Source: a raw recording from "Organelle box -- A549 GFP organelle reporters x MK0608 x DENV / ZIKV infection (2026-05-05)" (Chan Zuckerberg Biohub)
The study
Live human A549 lung adenocarcinoma cells carrying one GFP organelle marker and one mCherry virus reporter are imaged with or without dengue or Zika virus, and with MK-0608, an inhibitor of viral genome replication, or its solvent DMSO.

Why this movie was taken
It is one of many fields in a systematic collection, not chosen for what it shows. These cells are uninfected and given 30 µM MK-0608; uninfected DMSO fields (well B2) are the vehicle comparison. Top left: GFP-SEC61B, marking endoplasmic reticulum (maximum projection, possibly not the full cell depth). Top right: label-free phase, one plane. Bottom left: mCherry pAL40, a dengue infection sensor; from general knowledge, such sensors are anchored in the endoplasmic reticulum and move to the nucleus when cut by viral protease. Bottom right: merge, GFP green, mCherry magenta. Spinning-disk confocal, 0.353 µm per pixel. Only four frames, at 0, 6, 12 and 18 h after the first, so cells may move, divide or detach unseen. Fixed contrast, gamma 0.7; bright parts can saturate. No bleaching, drift or focus correction.

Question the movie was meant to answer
In uninfected cells given the drug, do the endoplasmic reticulum marker, the sensor's location, or cell number and shape change over 18 h?

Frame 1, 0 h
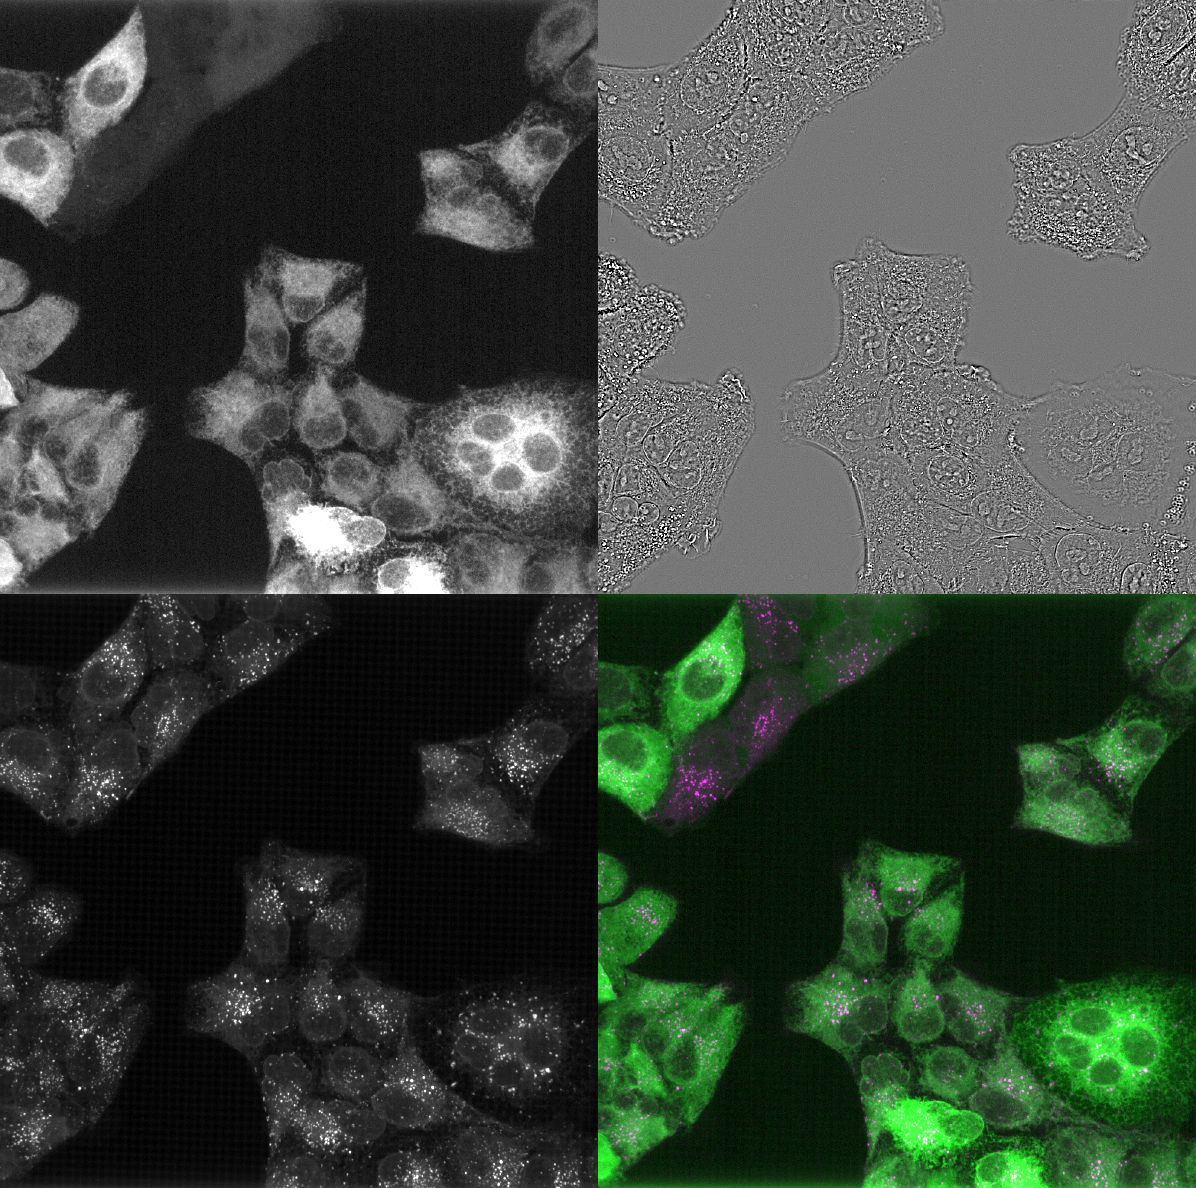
These A549 cells are lung epithelial cells growing as spread, adherent islands with open substrate between them. SEC61B belongs to the Sec61 channel, which passes newly made proteins into the endoplasmic reticulum (ER), so its GFP tag outlines the ER and the nuclear envelope continuous with it. The mCherry sensor should stay tethered to ER membrane until dengue protease cuts it and its reporter part enters the nucleus, as in a published sensor of this design (PMC9640912). MK-0608 is a nucleoside analogue known to block the viral RNA polymerase (PMC4862633). With no virus here, the experiment asks whether the drug alone disturbs host cells or trips the sensor.

At this first time point most cells look healthy: they are flat and attached, with intact nuclear rims and ER filling the cytoplasm. A few at the left margin are thicker and granular, with the nucleus hidden or unclear. SEC61B level varies widely, from nearly unlabelled cells in the upper-left island to two saturated ones, probably reflecting uneven transgene expression. One giant cell holds at least four nuclei within dense central ER that opens into a peripheral network; failed cytokinesis or fusion could explain it. The sensor appears uncut, since nuclei stay dimmer than the cytoplasm beside them. It gives a faint cytoplasmic and nuclear-rim signal plus many bright cytoplasmic puncta, perhaps lysosomes holding acid-resistant mCherry, or aggregates.

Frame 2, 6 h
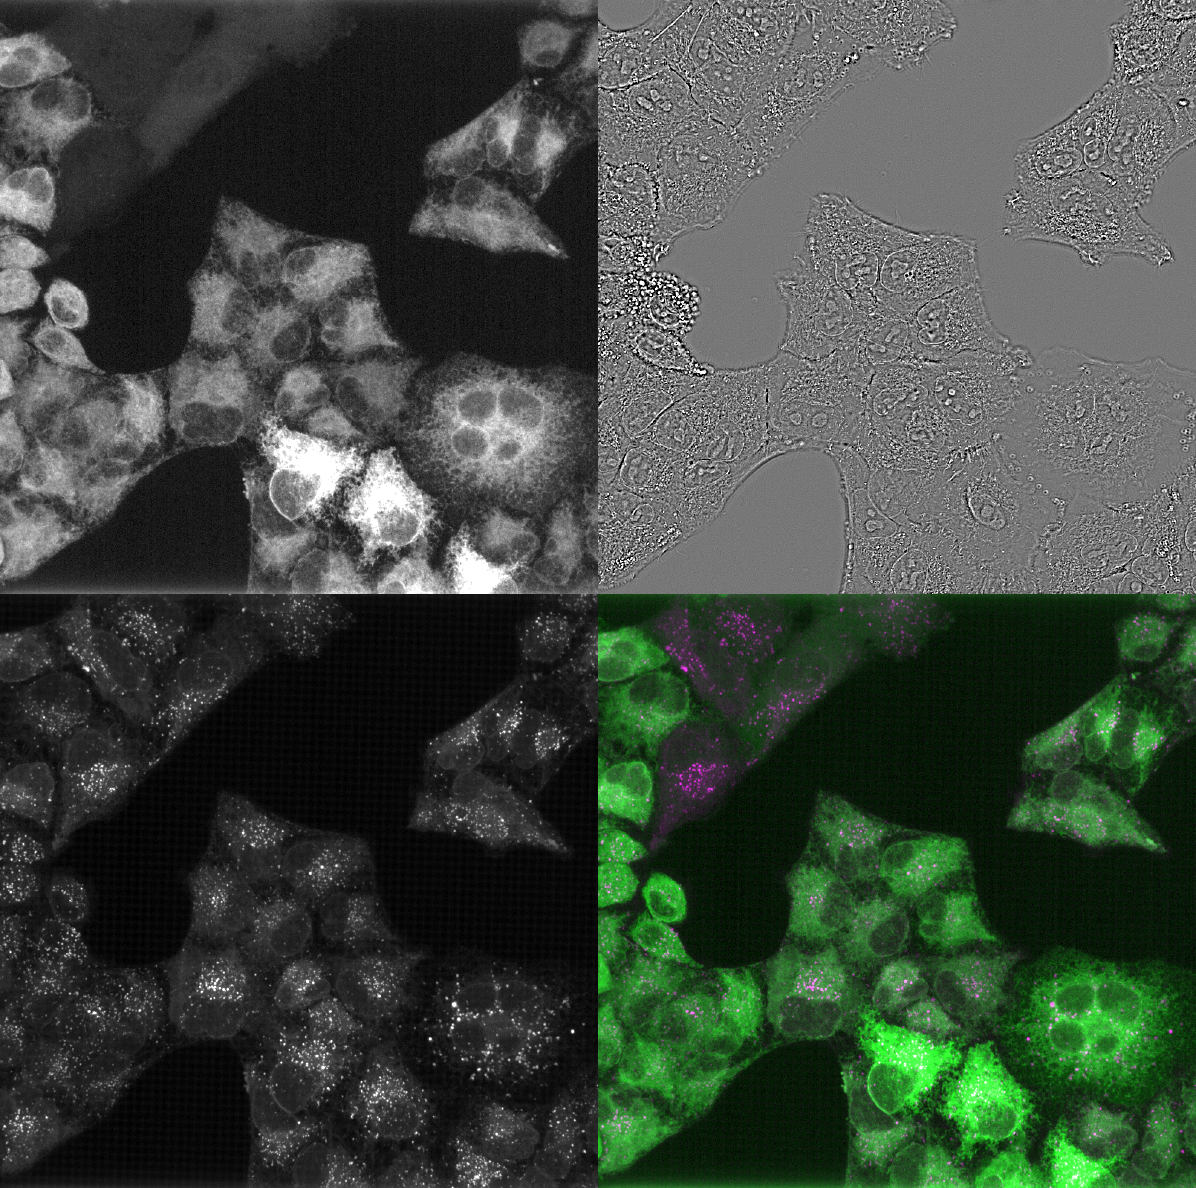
The cells are still motile and adhesive after six hours in the drug. The left and central islands have spread across the gap between them and now touch, forming a continuous bridge over an arch of bare substrate. A narrow foot from the upper-left island also reaches the compact cells at the left margin. Cells at the top of the central group have rearranged into a broader, pointed front, so crawling and shape change probably closed the gap. Division may have helped, but no clear mitotic figure is visible, and cells crossing the field edge make the count unreliable.

SEC61B still fills the cytoplasm and outlines nuclei, with no general collapse or vacuolation of the ER. The giant cell keeps its four nuclei and peripheral network, but its perinuclear SEC61B has dropped by about a third while its sensor signal there fell much less and its outer network is nearly unchanged. Loss of focus is therefore unlikely; spreading of the central ER outward, GFP turnover or bleaching remain possible, since the field's median SEC61B also falls by about a tenth. At the left margin two small compact cells sit side by side where one larger thick cell lay at 0 h. They are perhaps recent sisters, though crowding or shuffling of neighbours could give the same picture.

The sensor remains in cytoplasmic puncta with no nucleus filled, giving no sign that the drug triggers cleavage.

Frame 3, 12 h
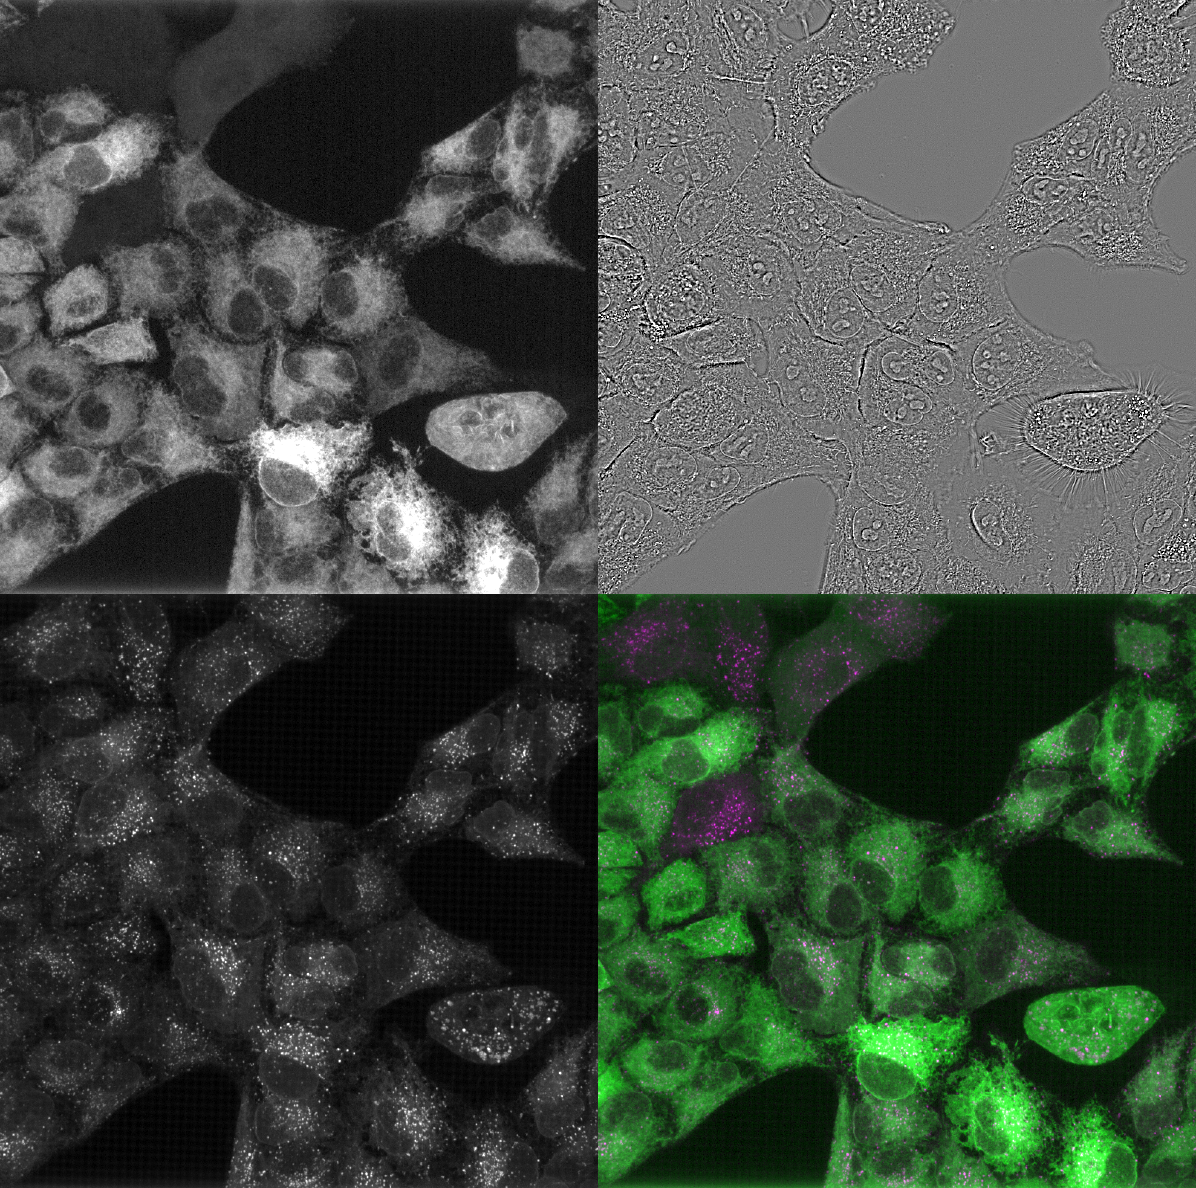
The giant multinucleate cell has pulled in its wide margin and become a compact oval, about 50 by 28 µm, still tied to the substrate by radiating retraction fibres. Its four round nuclear outlines have given way to irregular dark pockets crossed by SEC61B-labelled strands, phase shows no clear nuclear borders or nucleoli, and its ER no longer forms a spread network. Mitotic entry is the best explanation: adhesions dismantled at mitotic entry leave such fibres (PMC9106588), and ER is known to be excluded from spindles and chromosomes. Without a DNA marker, retraction under stress or early death remains possible, and one cell cannot implicate the drug.

A second, ordinary-sized cell in the left group is probably also in mitosis. SEC61B is shut out of a dark central zone that lacks a bright envelope rim, phase shows no clear nucleus or nucleoli there, and sensor puncta crowd to one side.

Elsewhere, cells keep migrating and joining. The central group now meets the upper-left island along a broad front and, through a thin bridge, the right-hand one. The compact cells at the left have apparently enlarged into polygonal neighbours, so loose attachment was probably not their fate; recent division remains plausible. One of the strongly labelled cells has a nucleus split by a SEC61B-lined cleft, a fold of its envelope.

Most cells keep their reticular ER and nuclear rims, and sensor puncta persist with no mCherry-filled nucleus, so there is still no sign of cleavage.

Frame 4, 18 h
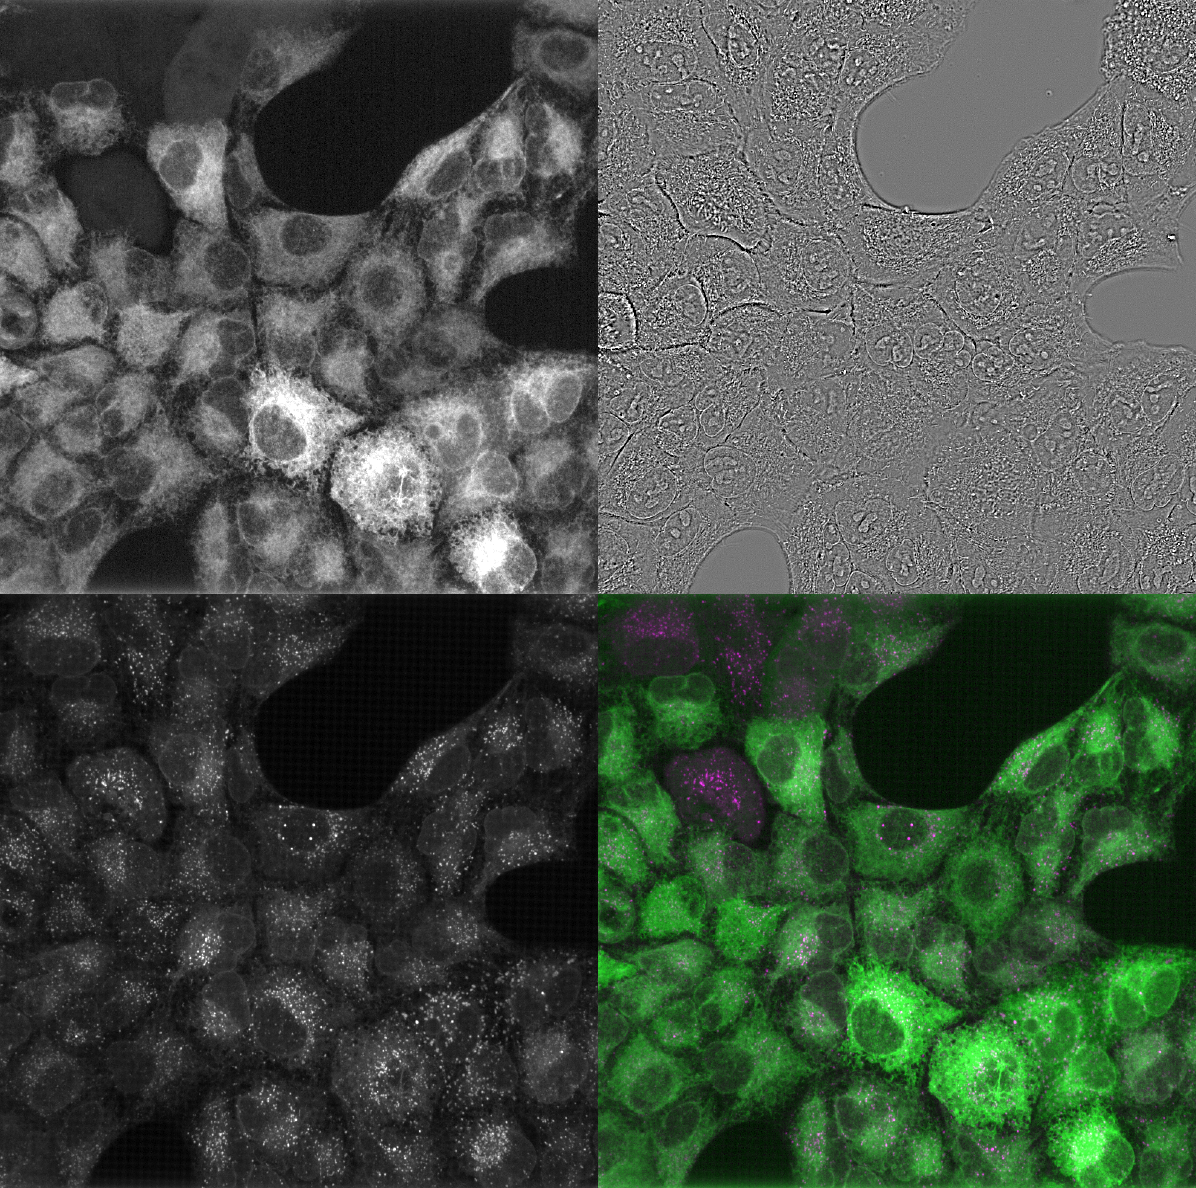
The compact giant cell probably completed mitosis or slipped out of it, then re-spread. No oval or retraction fibres remain, and its place is filled by flat, attached cells with at least four SEC61B-lined nuclei, including a paired set and a small round one beside a large one. Sparse, coarse sensor puncta like the giant cell's lie among them, supporting descent from it. This weakens the death explanation, though re-spreading without division, or detachment and replacement by neighbours, remains possible because the six hours between frames are unseen.

Other cells are probably dividing too. One nearly SEC61B-free cell, which had a visible nucleus six hours earlier, is now thick with no nuclear outline, its sensor puncta gathered around dark central blocks. A rounded cell at the left margin is a weaker candidate.

The islands have now merged into a nearly continuous sheet covering about 85% of the field, against roughly half at the start; the right-hand bridge is broad and the bare areas have shrunk. Spreading, migration and probably division contribute. The upper gap's smooth, concave edge suggests cells pulling together under tension.

The ER remains reticular. In the strongly labelled cell whose nucleus was cleft, a straight SEC61B strand with branched ends now crosses the nuclear region, and the nucleus can no longer be made out in phase. This could be a deeper envelope fold, overlying ER or the start of mitosis. Sensor puncta persist and no nucleus fills with mCherry, so there is no sign of cleavage through 18 h. Vehicle fields close their gaps over a similar range and also keep reticular ER, so no gross drug effect is evident.

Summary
These uninfected A549 cells remain adherent and migratory throughout 18 h in MK-0608, while their ER stays organised. SEC61B marks the ER and the nuclear envelope joined to it; the sensor, probably ER-tethered, should release mCherry to the nucleus only after viral protease cuts it. At 0 h the cells form separate islands covering about half the field. By 6 h the left and central islands have joined, by 12 h the central group meets the upper-left island broadly and the right-hand one by a thin bridge, and by 18 h a nearly continuous sheet covers about 85% of the field. Spreading and crawling, probably with division, explain this closure; besides the giant cell, one ordinary cell at 12 h and another at 18 h look mitotic. The giant cell, with at least four nuclei, is spread at 0 and 6 h. At 12 h it is a compact oval on retraction fibres, without clear round nuclear outlines. At 18 h flat cells with SEC61B-lined nuclei occupy its place, consistent with mitosis or mitotic slippage followed by re-spreading, but its fate is unseen. Sensor puncta remain cytoplasmic throughout.

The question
The movie answers this partly. All four frames show reticular ER and nuclear rims in most cells, without general collapse or vacuolation, and no nucleus filled with mCherry: nuclei typically carry about 0.6 of the sensor signal beside them, the same as in vehicle fields. The drug alone therefore gives no visible sign of sensor cleavage here, though no infected cell shows what a positive response looks like. Cell cover clearly rises and cell number probably does too, but crossings at the field edge prevent a reliable count. Shapes change through spreading and crowding. In three drug fields cover rose about 1.7-fold, in three DMSO fields 1.35- to 1.7-fold; median SEC61B fell by 3–21% with drug and 14–30% without, and the sensor median changed little in either. DMSO fields also contain multinucleate cells, compact probably mitotic cells and the same puncta. So no gross drug effect is evident, but one well per treatment, with fields that may overlap and start at different density, cannot exclude a subtle one.

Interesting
1. The giant cell's compaction at 12 h and replacement by cells with unequal nuclei at 18 h could be a polyploid mitosis, producing aneuploid daughters, or slippage; in other cancer lines polyploid cells can divide multipolarly (PMC6721694). Mitotic entry is likely; the outcome is uncertain. Imaging every 5–10 minutes with a DNA marker would separate these from death and replacement.

2. A strongly SEC61B-labelled cell has a creased nucleus in phase at 6 and 12 h, cleft by a SEC61B line at 12 h, and probably the same cell has a branched strand over its nuclear region at 18 h, when phase no longer shows the nucleus. A deepening envelope fold, perhaps promoted by excess membrane protein, or early mitosis could explain it. Confidence is low from one cell; z-stacks with lamin and DNA markers, scored against SEC61B level, would test it.

3. Sensor puncta occur even in cells with almost no SEC61B signal, so GFP bleed-through cannot explain them and the two transgenes probably vary independently. Lysosomal turnover of the sensor is plausible, since mCherry is known to stay fluorescent in lysosomes (PMC3931630), but untested here; LAMP1 or LysoTracker co-labelling and lysosomal inhibition would distinguish it from aggregates.

